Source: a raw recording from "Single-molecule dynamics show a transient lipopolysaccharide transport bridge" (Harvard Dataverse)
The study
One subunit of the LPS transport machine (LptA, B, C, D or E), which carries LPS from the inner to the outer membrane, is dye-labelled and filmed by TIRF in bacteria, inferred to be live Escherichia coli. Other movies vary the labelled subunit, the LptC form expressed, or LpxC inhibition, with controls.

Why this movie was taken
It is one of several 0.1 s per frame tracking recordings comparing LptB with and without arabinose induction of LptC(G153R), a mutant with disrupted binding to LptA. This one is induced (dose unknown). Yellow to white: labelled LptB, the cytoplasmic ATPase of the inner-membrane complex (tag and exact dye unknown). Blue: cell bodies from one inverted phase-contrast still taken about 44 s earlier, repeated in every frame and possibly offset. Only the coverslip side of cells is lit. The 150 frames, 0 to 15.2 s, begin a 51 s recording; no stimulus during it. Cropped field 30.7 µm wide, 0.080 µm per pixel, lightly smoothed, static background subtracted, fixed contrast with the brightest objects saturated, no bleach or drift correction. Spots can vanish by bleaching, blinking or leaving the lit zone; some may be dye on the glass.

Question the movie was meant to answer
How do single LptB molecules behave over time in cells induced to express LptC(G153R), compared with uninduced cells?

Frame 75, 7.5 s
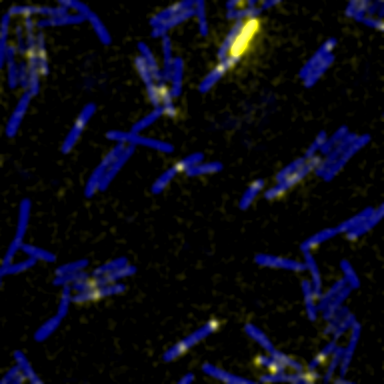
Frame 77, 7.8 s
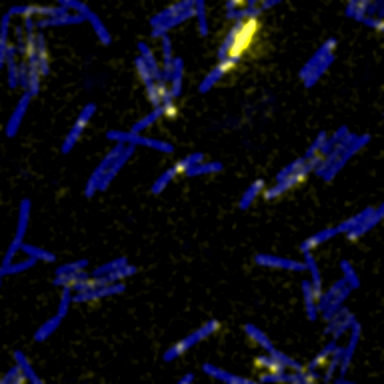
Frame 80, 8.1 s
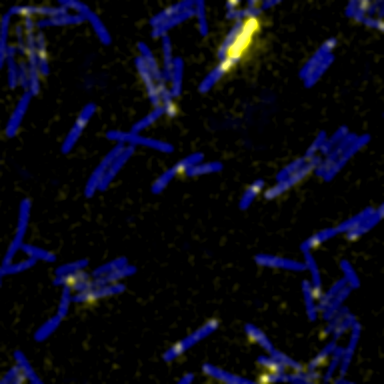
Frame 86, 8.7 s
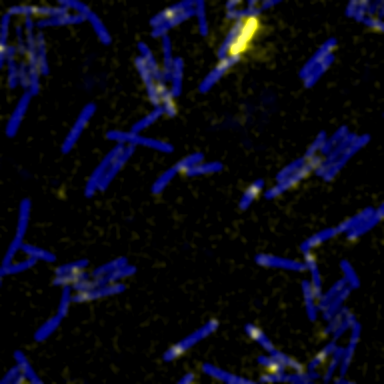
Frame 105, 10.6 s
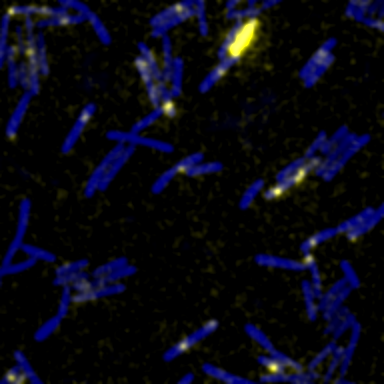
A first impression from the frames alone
Residual held LptB may be concentrated in particular cells. LptB at the bend faded by 6.0 s, but signal is back at about the same place in frames from 7.5 s. A second spot about 1.3 µm away, in the next part of the chain, is in nearly the same place in the sampled frames from 8.7 to 11.2 s. The two are visible together at 10.4 to 10.6 s, so they are separate molecules. The fan-shaped and elongated cells show mostly creeping or spreading LptB over the same time. Known from other work: arabinose promoters can respond all-or-none between cells at subsaturating dose. Inference: residual bridging could belong to poorly induced cells rather than being a small fraction in every cell, which would change the reading of the 6 to 9% still fraction.

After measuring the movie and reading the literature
No sign that held LptB favours certain cells
In one chain of bacteria one labelled transporter molecule lingered and another, next door, moved almost as much as usual; across three induced movies held molecules were not concentrated in particular cells beyond chance, although so few molecules were seen per cell that only an extreme concentration could have been ruled out.

Do LptB molecules that stay put in cells expressing LptC(G153R) belong to a few cells that failed to induce it? Nothing here reports induction per cell, so cause cannot be tested, only clustering.

The sighting is mostly real. A spot at the bend of the chain is lit in frames 13-59, dark for 1.5 s, then back in frames 75-81 and 86-107; a second, in the next cell, is tracked in frames 83-124. They overlap for about 2 s, in different segmented cells. But the bend spot returned about 0.14 µm from where it vanished, at similar brightness, so one blinking molecule is simplest. And the lower spot is ordinary: the 21st-41st percentile of displacement among 39 long tracks, against the 0-10th for the bend spot. So one of two is clearly held, and an equally held molecule sits in another colony for 7 s.

I assigned tracks to single cells in five movies. In this movie, five held tracks lie in five of 46 cells. Over three induced movies (77 molecules, 37 cells, reappearances merged), still fraction varied between cells as shuffling predicts: ratio 0.94, p=0.57. The same test would have caught near-complete sorting into 25-40% of cells in 93-97% of simulations, but partial sorting in only about 30%. It detects pooled clustering in the uninduced movies (1.60, p=0.035), so clustering need not come from induction.

Other measurements are weaker or lean the other way. Same-cell held pairs match chance (1 against 0.88), but that test has 4-37% power. One of three induced movies leans towards clustering (p=0.067). Step size differs between cells in four of five movies, induced and not. Companions of held molecules, kept >0.8 µm away so that reappearances are excluded, come from only eight cells, with mobility between the induced and uninduced medians (0.165 against 0.150 and 0.193 µm). This replaces an earlier comparison contaminated by reappearances and does not decide the matter.

Sampling could have produced the impression: sparse still frames hid the lower spot's movement and the other held molecules, and the spot-rich crop, the 15 s excerpt and TIRF's one-sided view leave few molecules per cell. Cell outlines come from one earlier still; smoothing and per-movie contrast alter brightness, not these positions.

All-or-none arabinose induction is established (PMC3935871); the dose here is unknown. Near-complete confinement of held LptB to a minority of cells is unlikely; partial concentration is unsupported but open. That 'held' means bridged is inference. The source paper could not be opened.

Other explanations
1) All-or-none induction with held molecules almost only in poorly induced cells: about 5%. For: such arabinose responses exist. Against: pooled clustering p=0.57 with 93-97% power for near-complete sorting. Companion molecules do not settle it (8 cells, intermediate mobility).
2) Partial or graded concentration in less induced cells: about 20%. For: other3 p=0.067; 4 of 8 companion cells above 0.165 µm; log-MSD varies between cells. Against: pooled ratio 0.94; the pooled uninduced movies, with no induction to vary, also cluster (1.60, p=0.035), so cell tilt, crowding or a local dye effect could give it. Power about 0.1-0.3, so not excluded.
3) A preferred holding site at the bend used by two molecules: about 15% (a separate question from 1 and 2). Against: return within about 0.14 µm at similar brightness. Not excluded.
4) Dye on glass under the chain: under 5%. The stuck spot nearby lasts all 150 frames with flat MSD; both chain spots creep.
5) Drift or repeated frames: excluded. Stuck spots keep Rg about 0.055 µm and there are no duplicate frames.

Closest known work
Nearest opened: PMC3935871 (passages). Single-cell arabinose induction in E. coli: heterogeneous timing, all-or-none production, rapid and homogeneous at high arabinose; cites Siegele and Hu 1997 for mixed populations at subsaturating dose. Same: the premise. Differs: ara operon reporter, no Lpt, no tracking. What would be left as new is a link between induction per cell and held LptB, which these data do not show. PMC3711423 (passages): arabinose intake noise gives cell-to-cell diversity for 1-2 h. PMC12498426 (passages): cites the source and describes transient Lpt jelly-roll interactions; structural. PMC9972910 (passages): LptF suppressors of LptC loss; no tracking or G153R. PMC6120080 (not opened, abstract only): membrane protein diffusion in B. subtilis. PMC10842706 (source): could not be opened.

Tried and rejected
Coarse segmentation merged colonies (main p=0.037); replaced by ridge segmentation, giving p=0.18 raw and 0.60 merged. Raw tracks count one blinking molecule several times: other4 p=0.027 raw, 0.39 merged. My earlier companion result (0.133 against 0.196 µm) is withdrawn: 'companions' included reappearances of the held molecule itself. With companions >0.8 µm away it becomes 0.165 µm in 8 cells, no longer evidence for normal induction. Its control failed too: only 2 uninduced cells qualified. My earlier power of 87-98% applied to an extreme mixture; wider merging and realistic shuffles gave 0.10-0.97. In a check uninduced movies clustered strongly (p=0.006 and <0.001 merged); wider merging left p=0.053 and 0.80, pooled 0.035. Co-visible same-cell pairs: correlations -0.28, -0.09, 0.18 (14, 23, 38 pairs). Looser held cut: 4 pairs against 3.18 expected, p=0.39. Held share of long tracks, 8-19% induced and 17-31% uninduced, is biased by track length. Side result: window-Rg histograms are two-peaked in 2 of 2 uninduced movies and single-peaked near 0.13 µm in 4 of 4 induced; this may be the source's own result, and day, temperature or dye load could contribute.

